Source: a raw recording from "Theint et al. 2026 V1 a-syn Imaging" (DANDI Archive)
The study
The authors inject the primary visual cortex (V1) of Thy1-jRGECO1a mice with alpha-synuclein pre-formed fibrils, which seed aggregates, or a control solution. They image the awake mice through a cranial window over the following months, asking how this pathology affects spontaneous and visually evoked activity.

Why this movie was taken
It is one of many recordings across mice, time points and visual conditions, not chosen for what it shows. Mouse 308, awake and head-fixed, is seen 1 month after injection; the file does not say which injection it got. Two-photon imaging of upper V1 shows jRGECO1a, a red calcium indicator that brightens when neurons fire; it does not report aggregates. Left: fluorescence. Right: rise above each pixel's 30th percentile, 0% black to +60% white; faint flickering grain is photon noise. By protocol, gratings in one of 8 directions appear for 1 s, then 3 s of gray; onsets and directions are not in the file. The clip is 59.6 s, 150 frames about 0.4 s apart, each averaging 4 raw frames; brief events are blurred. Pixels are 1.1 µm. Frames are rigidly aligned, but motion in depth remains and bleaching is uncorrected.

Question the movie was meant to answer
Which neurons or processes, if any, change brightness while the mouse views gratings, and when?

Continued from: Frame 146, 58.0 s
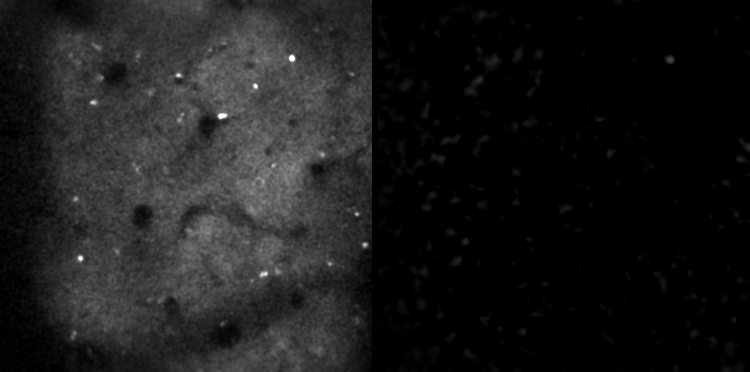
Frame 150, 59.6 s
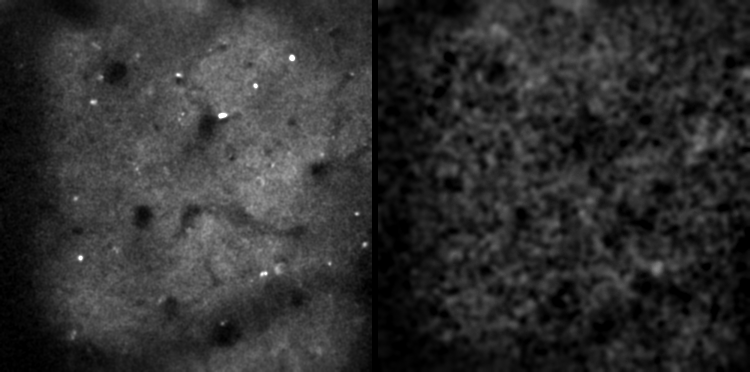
The neuropil ends the clip with another surge on the grating clock. It stays near baseline through 58.4 s, lifts slightly in the upper-left tissue at 58.8 s, rises across the field by 59.2 s and remains high at 59.6 s, one 4 s cycle after 55.2 s. The upper-right punctum keeps a steady brightness throughout, and the vessel outlines and the process near the upper-left vessel change little until 59.6 s. Calcium entry into many dendrites and axons therefore explains this onset better than movement alone.

The neuron beside the lower puncta rises to 13% at 58.4 s while the neuropil is quiet, weakens, then reaches about 25% at 59.6 s, well above its surroundings. Firing is the likelier cause, because its earlier rises came without matching change in the punctum beside it.

Overall, stimulus-locked neuropil activity is the best-supported response. The neuron beside the branching vessel tends to brighten shortly after each surge begins, making it the best candidate for a single neuron's grating response. The neuron beside the lower puncta fires in bouts without clear locking. Without onset times, directions or the injection's identity, neither tuning nor an effect of alpha-synuclein can be judged.

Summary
Gratings probably drive excitatory input into the dendrites and axons of superficial V1. Calcium enters, jRGECO1a brightens, and clearance dims it again within a few hundred milliseconds. The neuropil shows this as field-wide surges of about 5 to 14%, lasting about 1 s and beginning every 4 s from 3.2 to 59.2 s, fifteen in all. The weakest come near 31, 39 and 47 s. The tissue empties between surges, usually with a weaker rebound in mid-cycle.

Some movement runs with this rhythm: puncta between the upper-left and central vessels dim as the neuropil empties. The upper-right punctum hardly changes and only appears to, as its surroundings darken. The largest movement comes near 26 to 29 s.

Two ring-shaped structures are neuron cell bodies about 14 µm across. The one beside the branching vessel brightens shortly after many surges begin, and has one long episode from 23.6 to about 32.4 s, strongest at 27.2 to 28.0 s. The one beside the lower puncta fires in separate bouts of up to 45%.

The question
The movie answers this partly. The neuropil changes most reliably. The 4 s cycle accounts for about half of its variation here, but for less than a tenth in two recordings of the same mouse before a black screen, 1 and 2 months later. The intense upper-right punctum and the vessel gaps gain far less, so neither gain changes nor screen light explain the surges. Movement probably deepens the falls.

Two neurons also change. The one beside the branching vessel peaks about 0.4 to 0.8 s after surges begin, for example at 7.6, 12.0, 16.0 and 56.0 s, and is the best candidate for a grating response, though depth movement contributes. The one beside the lower puncta brightens near 6.8, 11.2, 13.2, 14.8, 19.2, 22 to 25.6, 28.4, 33.6, 37.6, 46, 48 and 51.2 s, without clear locking. Its neighbouring punctum does not follow, so firing is likely. Without onsets and directions, no grating response can be confirmed, tuning cannot be measured, and no alpha-synuclein effect can be judged.

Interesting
1. The two neurons behave differently under the same stimuli. One trails the shared surges; the other often fires between them, as at 6.8, 33.6 and 46 s. In other mice, only about half of superficial layer 2/3 neurons respond to gratings (PMC7092962), so the second may be driven by something else. I am fairly confident of the difference. Repeated trials with logged onsets and running would test it.

2. The long episode beside the branching vessel coincides with the largest movement and with a neuropil surge that fades unusually slowly. Running or arousal could raise firing, while displacement changes focus. Confidence is low to moderate. Volumetric imaging with a calcium-insensitive fluorophore would separate these.

3. The neuropil rebounds about 2 to 2.8 s after most surges begin, near 9.6, 13.2, 29.6, 33.2, 37.6, 41.2, 45.6, 49.6, 54.0 and 57.2 s. Offset responses, arousal or tissue settling could cause this. Varying grating duration while tracking pupil and running would test whether they follow offset.

